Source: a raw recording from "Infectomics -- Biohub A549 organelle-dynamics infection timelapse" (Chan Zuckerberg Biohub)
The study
The archive films live A549 human lung adenocarcinoma cells carrying fluorescent reporters, with and without flavivirus infection, on Mantis, a combined label-free and light-sheet microscope. With this marker there are 9 uninfected fields (well A2) and 45 dengue fields (MOI 5, five wells).

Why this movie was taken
It is one uninfected control field, with no virus or vehicle added, for comparison with the dengue wells. Nobody selected it, so it may be uneventful. Left panel: fluorescence, green = SEC61B (endoplasmic reticulum), magenta = pAL40 (viral infection reporter). From general knowledge, not the record, such sensors are anchored in the endoplasmic reticulum and move into the nucleus when cut by the viral protease. Right panel: label-free phase of the same field, one plane. 67 frames, 30 min apart, 3 to 36 h after the other wells were infected; 0.227 µm per pixel. Fluorescence is a projection that may not span the whole cell depth, shown at fixed contrast with gamma 0.7; the brightest parts can saturate. Bleaching, drift and focus are uncorrected. Fields of one well may overlap, so they are not independent replicates.

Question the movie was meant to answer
Without virus, how do the cells, their endoplasmic reticulum and the reporter's location and brightness behave over 33 h?

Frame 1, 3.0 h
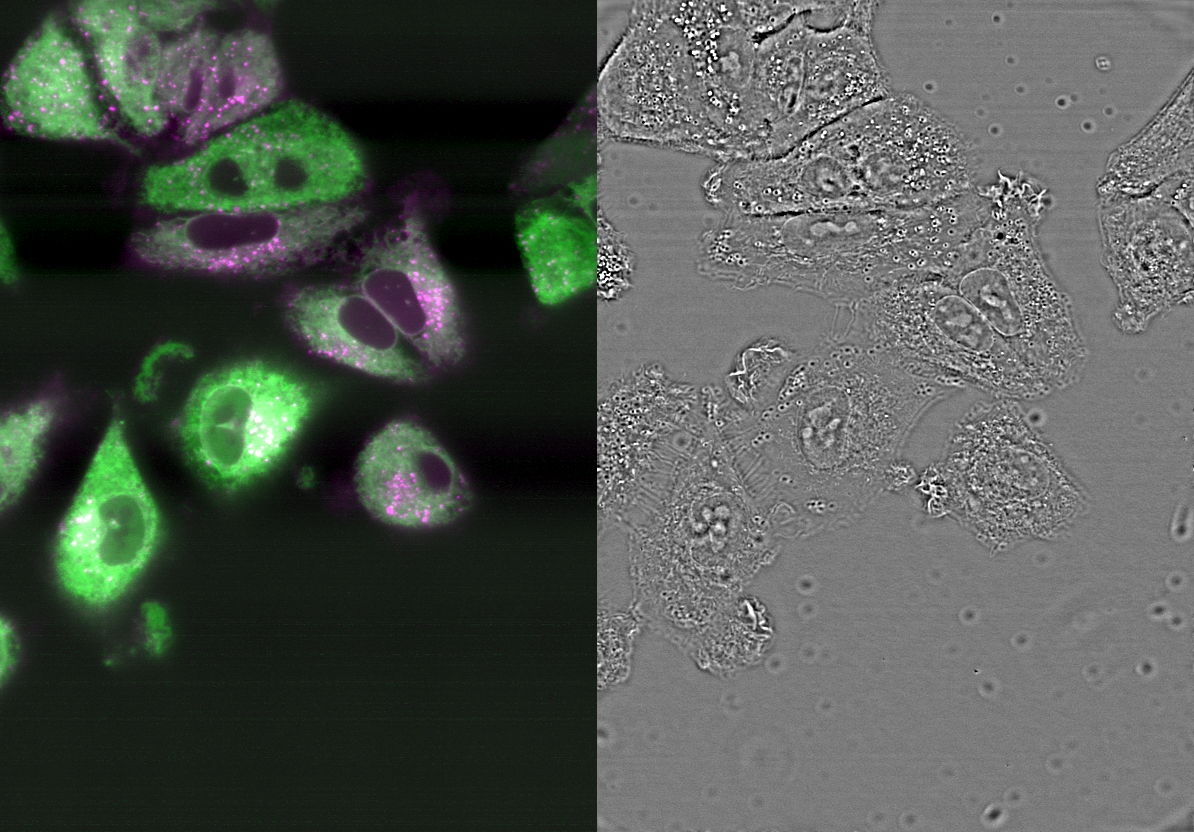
The A549 cells, a lung epithelial cancer line, are attached, spread and interphase-like. SEC61B marks the endoplasmic reticulum (ER), the membrane network where secretory and membrane proteins and many lipids are made. It fills the cytoplasm and continues into the nuclear rim; in one strongly expressing cell a branched line crosses the nucleus, probably a fold of the nuclear envelope. SEC61B brightness differs widely between neighbours, most likely reflecting unequal expression.

Dengue replicates on ER membranes, and its protease should release an ER-anchored sensor into the nucleus. With no virus here, the field tests how stable the ER and uncut reporter are. Reporter puncta cluster beside many nuclei, possibly in lysosomes, Golgi-associated compartments or aggregates, while several nuclei carry a faint diffuse signal. Nuclear signal alone therefore cannot prove infection; leakage, background cleavage, autofluorescence or out-of-focus light could contribute. A later rise in nuclear relative to cytoplasmic signal would be more informative.

Phase contrast reveals intact nuclei with prominent nucleoli, many granules or vesicles, and thin fibres and ruffled margins at cell edges. One upper cell appears to have two nuclei. Cells border one another in the upper group, but open substrate leaves room to migrate and divide. No cell is obviously rounded for mitosis or dying.

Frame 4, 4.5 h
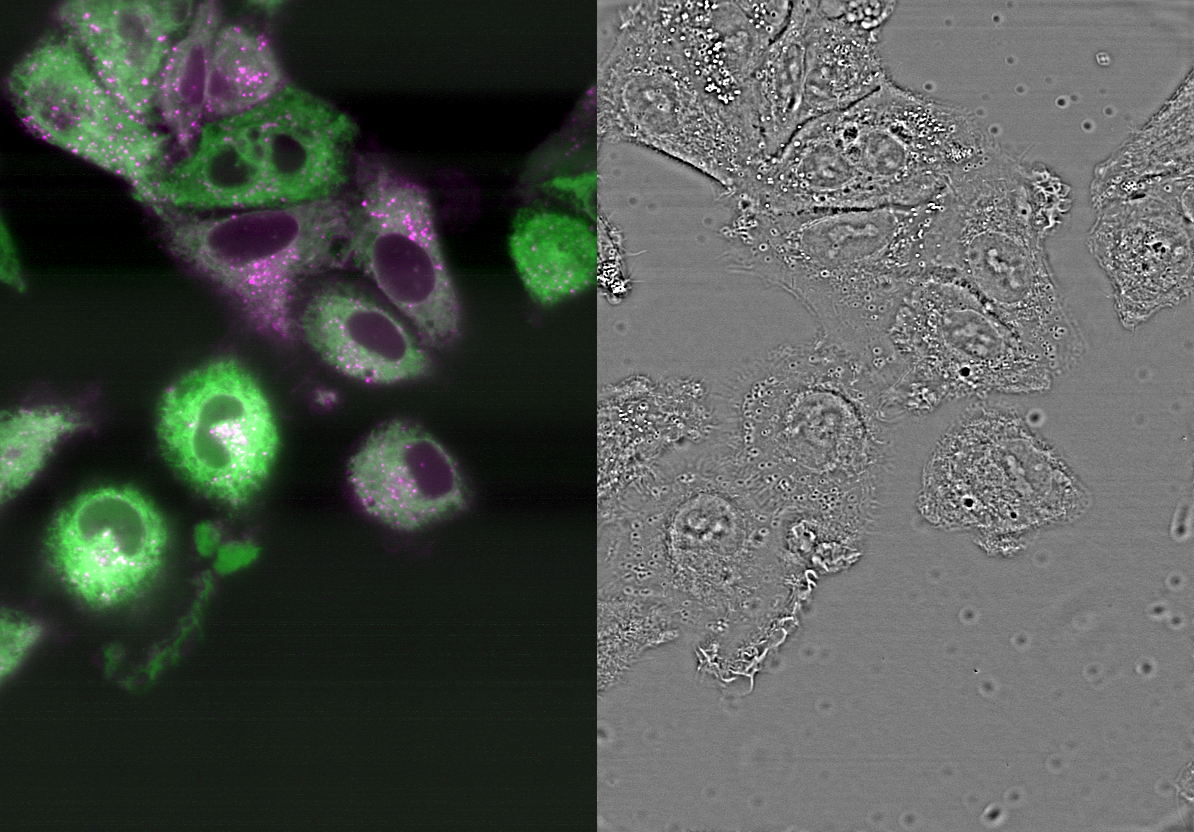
The A549 cells are actively motile, reorganising their edges and interiors without virus. In the two brightest SEC61B cells, margin ruffles vanish and reappear elsewhere within 30 minutes, probably by actin-driven protrusion and folding. The ruffles carry marker-channel signal, separated from the main ER by thin, dim lamella. ER rarely fills ruffles, so this may be a soluble fluorophore pool or mislocalised marker, which would also fit the diffuse signal in these nuclei.

The upper bright cell's nucleus becomes deeply notched, with reporter puncta gathered in the notch; the earlier line is therefore better read as an indentation of the envelope. Microtubule-based clustering around the centrosome could place organelles there. The cell below the binucleate one extends a puncta-rich protrusion, while two closely apposed cells move apart.

The binucleate cell develops rounded, SEC61B-poor spaces between its nuclei, perhaps vacuoles. Reporter puncta redistribute, but no sustained nuclear increase is evident.

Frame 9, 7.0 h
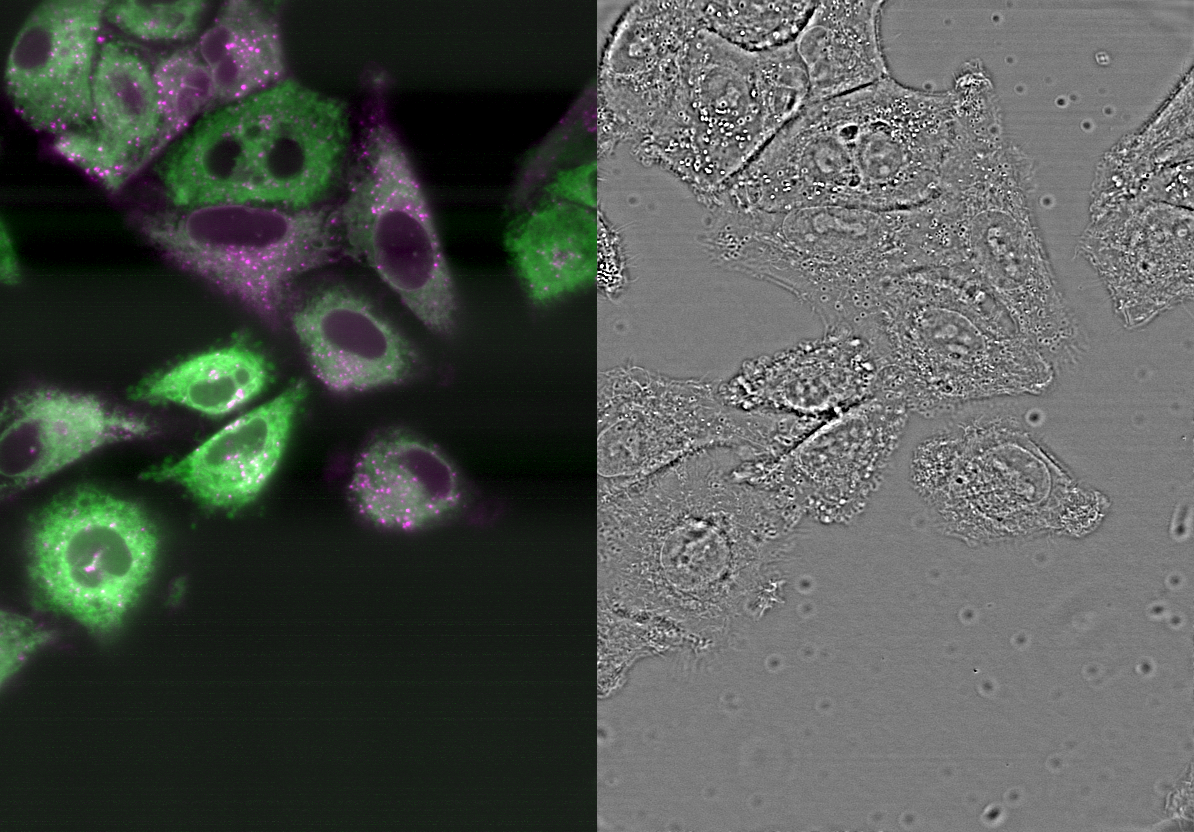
The upper bright cell divides, showing that the uninfected culture is proliferating. It still has an enclosed, indented nucleus at 6.0 h, is rounded and deeply furrowed at 6.5 h, and has become two respreading daughters by 7.0 h. Nuclear-envelope breakdown and chromosome segregation therefore fell within roughly half an hour, unseen.

Beforehand, its broad nuclear notch narrows into a puncta-lined cleft, supporting the earlier indentation reading. In other cells, centrosomal microtubules and dynein indent the envelope before breakdown, which may explain this. The lower bright cell's notch is now narrowing similarly, though it has not rounded.

Both daughters inherit SEC61B-rich ER and reporter puncta, and each quickly regains a nucleus that largely excludes SEC61B; the upper one's looks lobed. Neither nucleus accumulates reporter, so mitotic mixing left no obvious false infection signal here. The lower bright cell's large ruffles have mostly subsided, while its left-hand neighbour extends a process toward the daughters.

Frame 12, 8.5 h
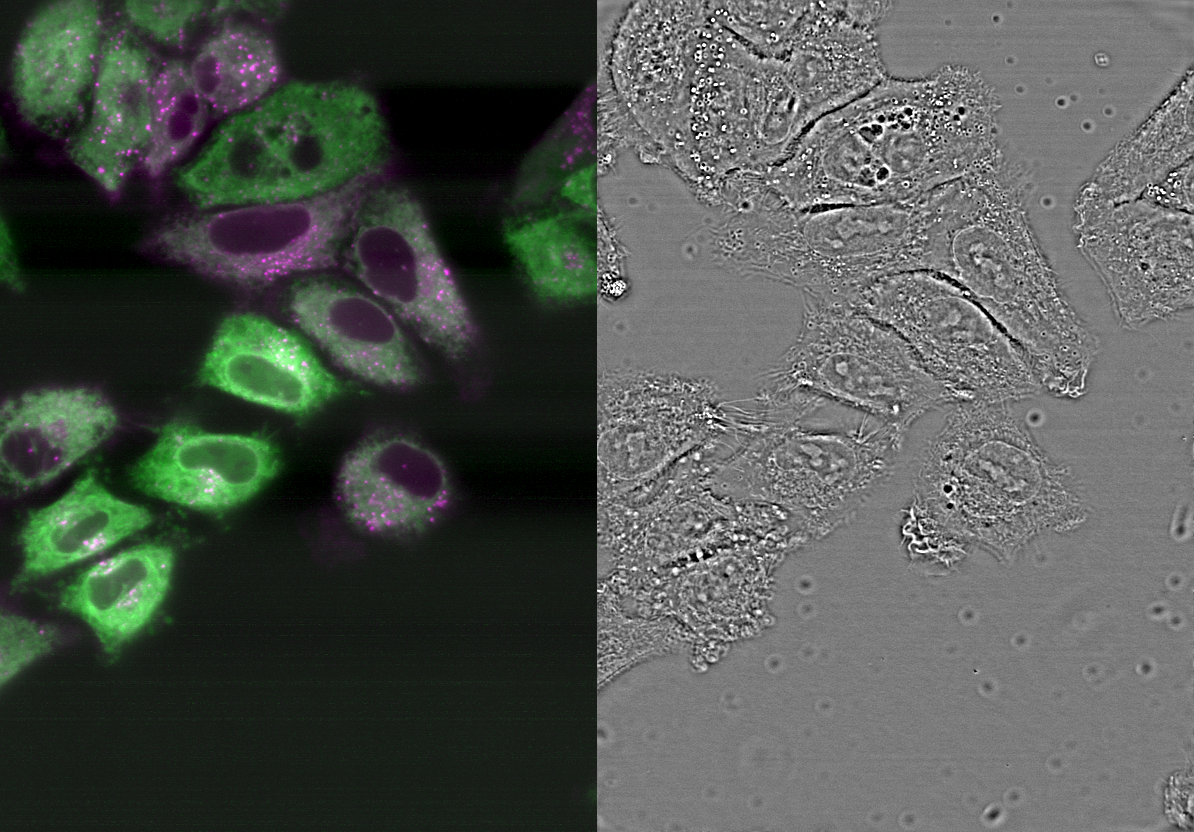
The lower bright cell has now divided too, so deep nuclear clefting preceded mitosis in both dividing cells. At 7.5 h its cleft is three-armed, with reporter puncta at the junction. By 8.0 h it is round and tethered by retraction fibres, its ER surrounding a small, irregular SEC61B-poor region that probably holds the chromosomes and spindle. At 8.5 h two daughters are respreading with SEC61B-excluding nuclei.

Clefting is not solely premitotic: the upper older daughter's nucleus, still lobed at 7.5 h, is a smooth oval by 8.5 h, probably as its envelope expands and remodels. These older daughters flatten and separate; a thin strand between them at 8.0 h is gone by 8.5 h, possibly a remnant bridge or retraction fibre. Their puncta regroup beside the nucleus, probably as the centrosomal microtubule array re-forms.

The binucleate cell gains larger, more numerous phase-dark, SEC61B-poor bodies, supporting vacuole growth, though lipid droplets are possible. No reporter shift into nuclei is evident.

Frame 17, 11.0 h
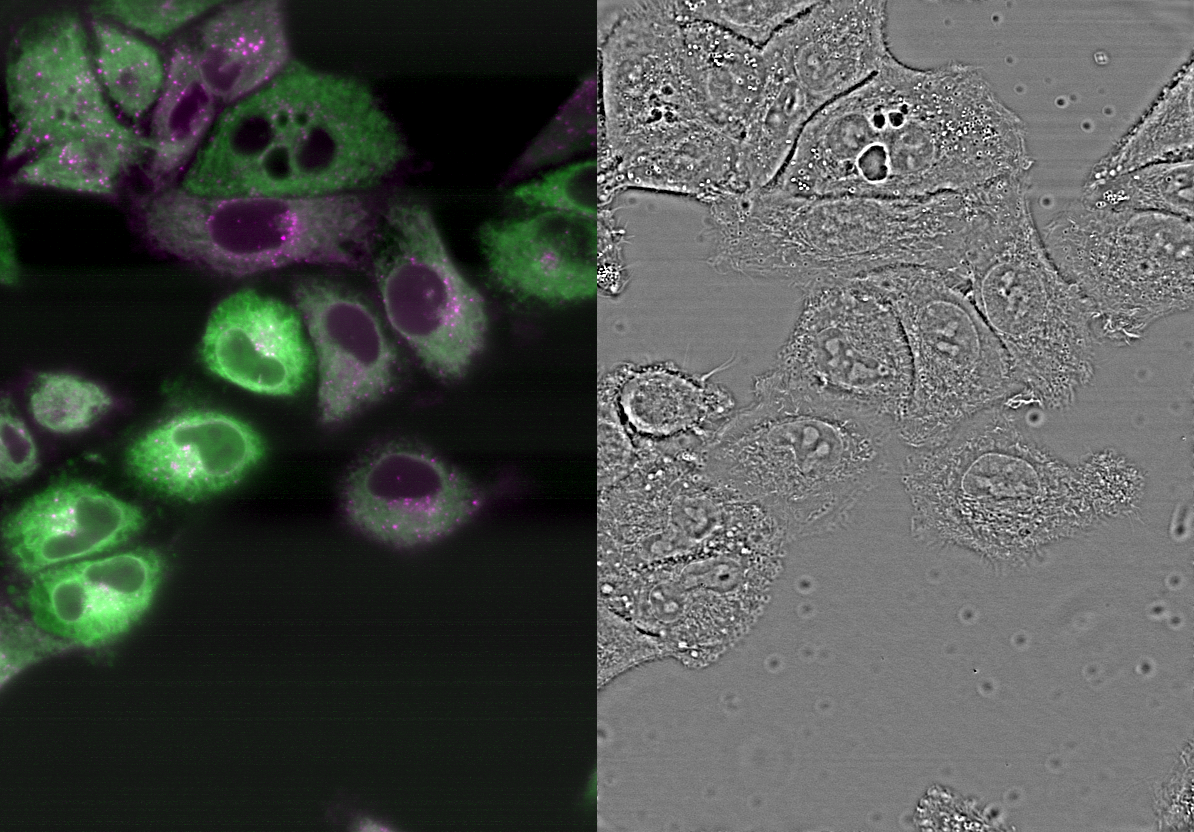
Two more uninfected cells divide. In the upper-left group, one rounds at 9.5 h and has two daughters by 10.0 h, which respread by 11.0 h. The cell at the left edge remains stretched, with an intact nucleus, at 10.0 h, is round at 10.5 h and has divided by 11.0 h. Its rounded nucleus shows no deep cleft in the frame before rounding. Clefting also returns in older daughters: the upper one's oval nucleus becomes bean-shaped around the reporter puncta, and the younger pair's nuclei become lobed. Clefting is therefore a poor mitotic predictor; perinuclear organelles and the cytoskeleton probably press on these nuclei.

The binucleate cell's SEC61B-poor bodies become fewer and larger, one filling an angular space between the nuclei and nearby ER. This suggests vacuole fusion or swelling. A left-hand neighbour develops similar bodies, so they are not unique to binucleation.

Puncta regroup around nuclei, but no sustained diffuse nuclear reporter increase appears, even after division.

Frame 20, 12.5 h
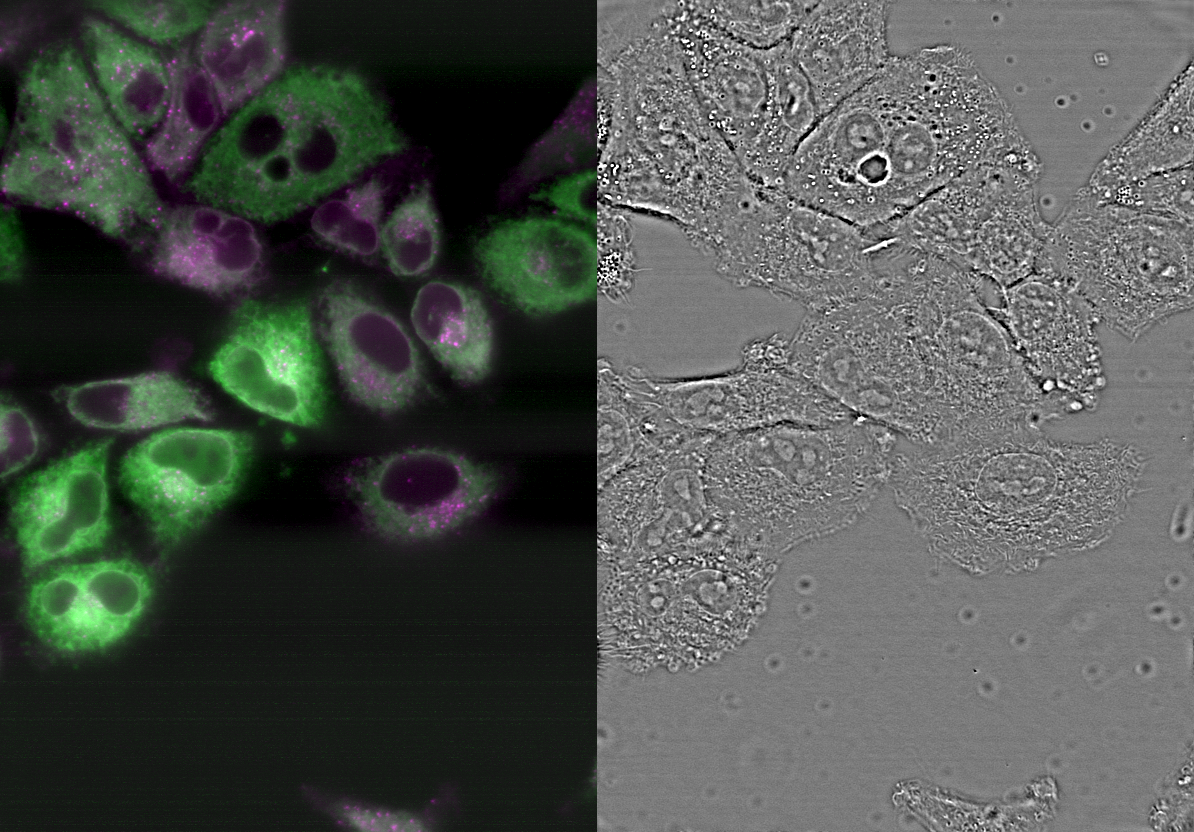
Two more A549 cells divide side by side, so the uninfected culture keeps proliferating. The cell beneath the binucleate one contracts by 11.5 h, its clear SEC61B-free nucleus replaced by central reporter puncta, and has two daughters by 12.0 h. A short, phase-bright rod between them is probably the midbody region of a lingering bridge. Its right-hand neighbour still has a nucleus, newly crossed by a cleft, at 11.5 h, yet forms two round daughters by 12.0 h, again placing division within about half an hour.

The daughters respread by 12.5 h as SEC61B-lined nuclei re-form, several of them lobed, supporting lobing as common in early G1. Reporter puncta look unevenly shared in the right-hand pair, perhaps because clustered organelles partition by chance. No daughter nucleus gains a strong reporter signal.

In the binucleate cell, the smaller bodies disappear while the largest persists without clear growth. This weakens the earlier fusion or swelling reading; shrinkage or emptying is also possible.

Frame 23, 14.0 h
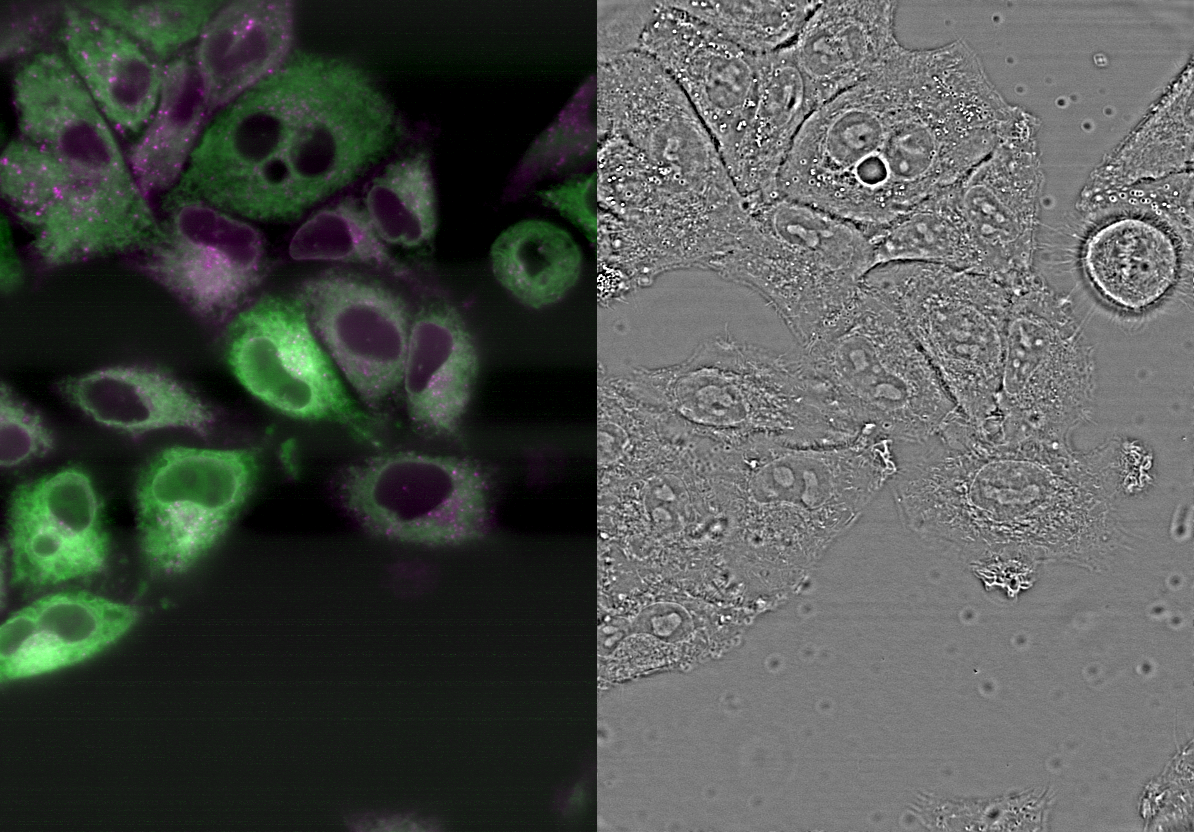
Another cell enters mitosis: the SEC61B-positive cell at the right edge is flat with a nucleus through 13.5 h, then round at 14.0 h, held by radiating retraction fibres. Its ER surrounds an irregular SEC61B-poor centre, and phase shows a narrow central band, probably chromosomes aligned at metaphase.

In one younger daughter of the lower bright cell, the dumbbell-shaped nucleus resolves by 13.0 h into a large and a small SEC61B-lined compartment, still apparent at 14.0 h. A lobe may have pinched off as a micronucleus, or a thin nuclear bridge may be unresolved. The newest daughters spread and their nuclei become less lobed; the midbody-like rod is no longer evident by 13.5 h, consistent with abscission or loss of focus.

The flat lower-right cell raises ruffles on successive margins. Faint reporter-channel signal in them hints at a soluble pool or autofluorescence, which could also contribute to the diffuse nuclear signal. No clear nuclear reporter increase appears.

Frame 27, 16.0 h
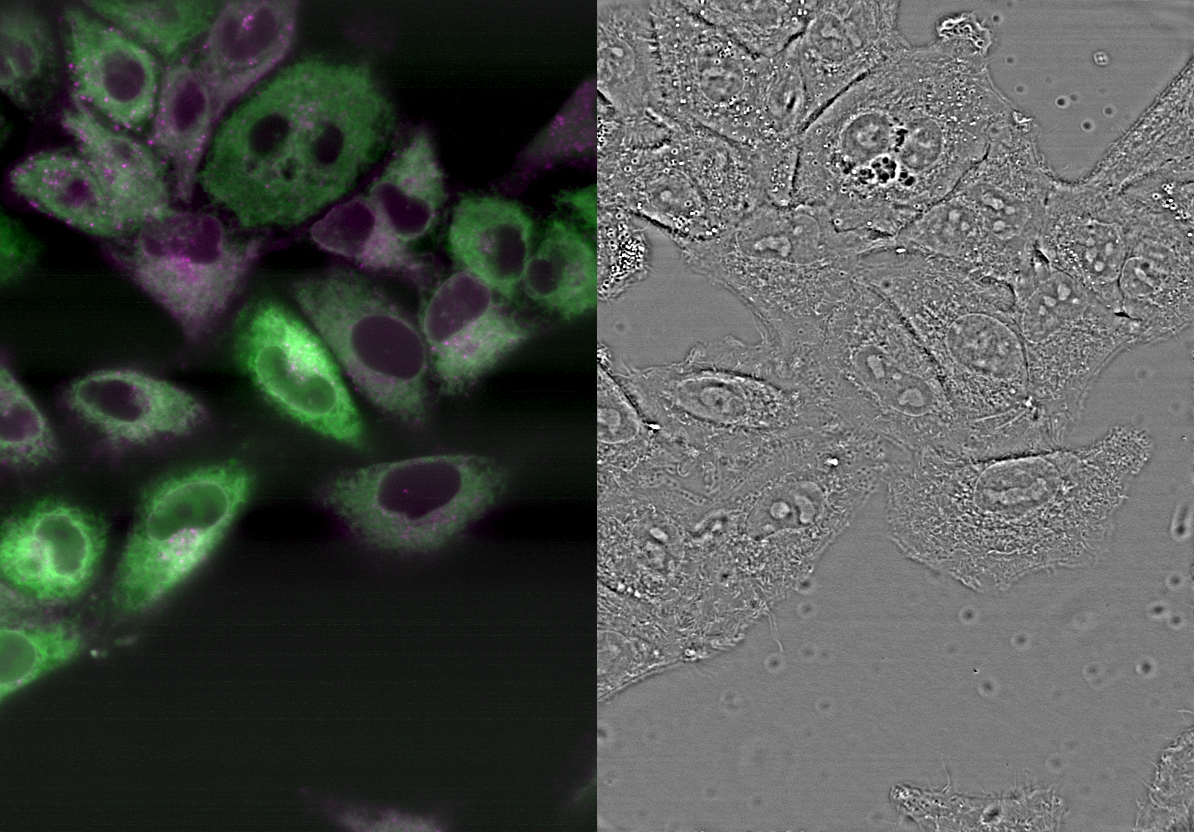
The uninfected culture keeps dividing. The right-edge cell has two daughters by 14.5 h, supporting the metaphase reading, and by 16.0 h they are spread with nucleoli and SEC61B-lined nuclei. The broad upper-left cell is flat with one nucleus at 14.0 h. At 14.5 h it has drawn up into large lobes on either side of a puncta-rich neighbour, which keeps its own nucleus throughout. By 15.0 h a rounded daughter with a re-forming nucleus lies beyond that neighbour, and by 15.5 h a second small rounded cell emerges on the near side and begins to spread. Two cells have become three, so vigorous blebbing during cytokinesis fits better than death; such blebs probably relieve cortical pressure.

In the binucleate cell, small phase-dark bodies gather around the large one from 14.5 h. The large one persists through 15.5 h but is replaced by a cluster by 16.0 h. Vacuole fission, perhaps of an endolysosome, now seems likelier than simple emptying, though separate shrinkage and new formation remain possible.

The possible micronucleus shrinks and becomes indistinct as the main nucleus bends around bright perinuclear ER; collapse, reconnection or movement out of focus could explain this. Reporter puncta remain mainly perinuclear, without a sustained nuclear increase.

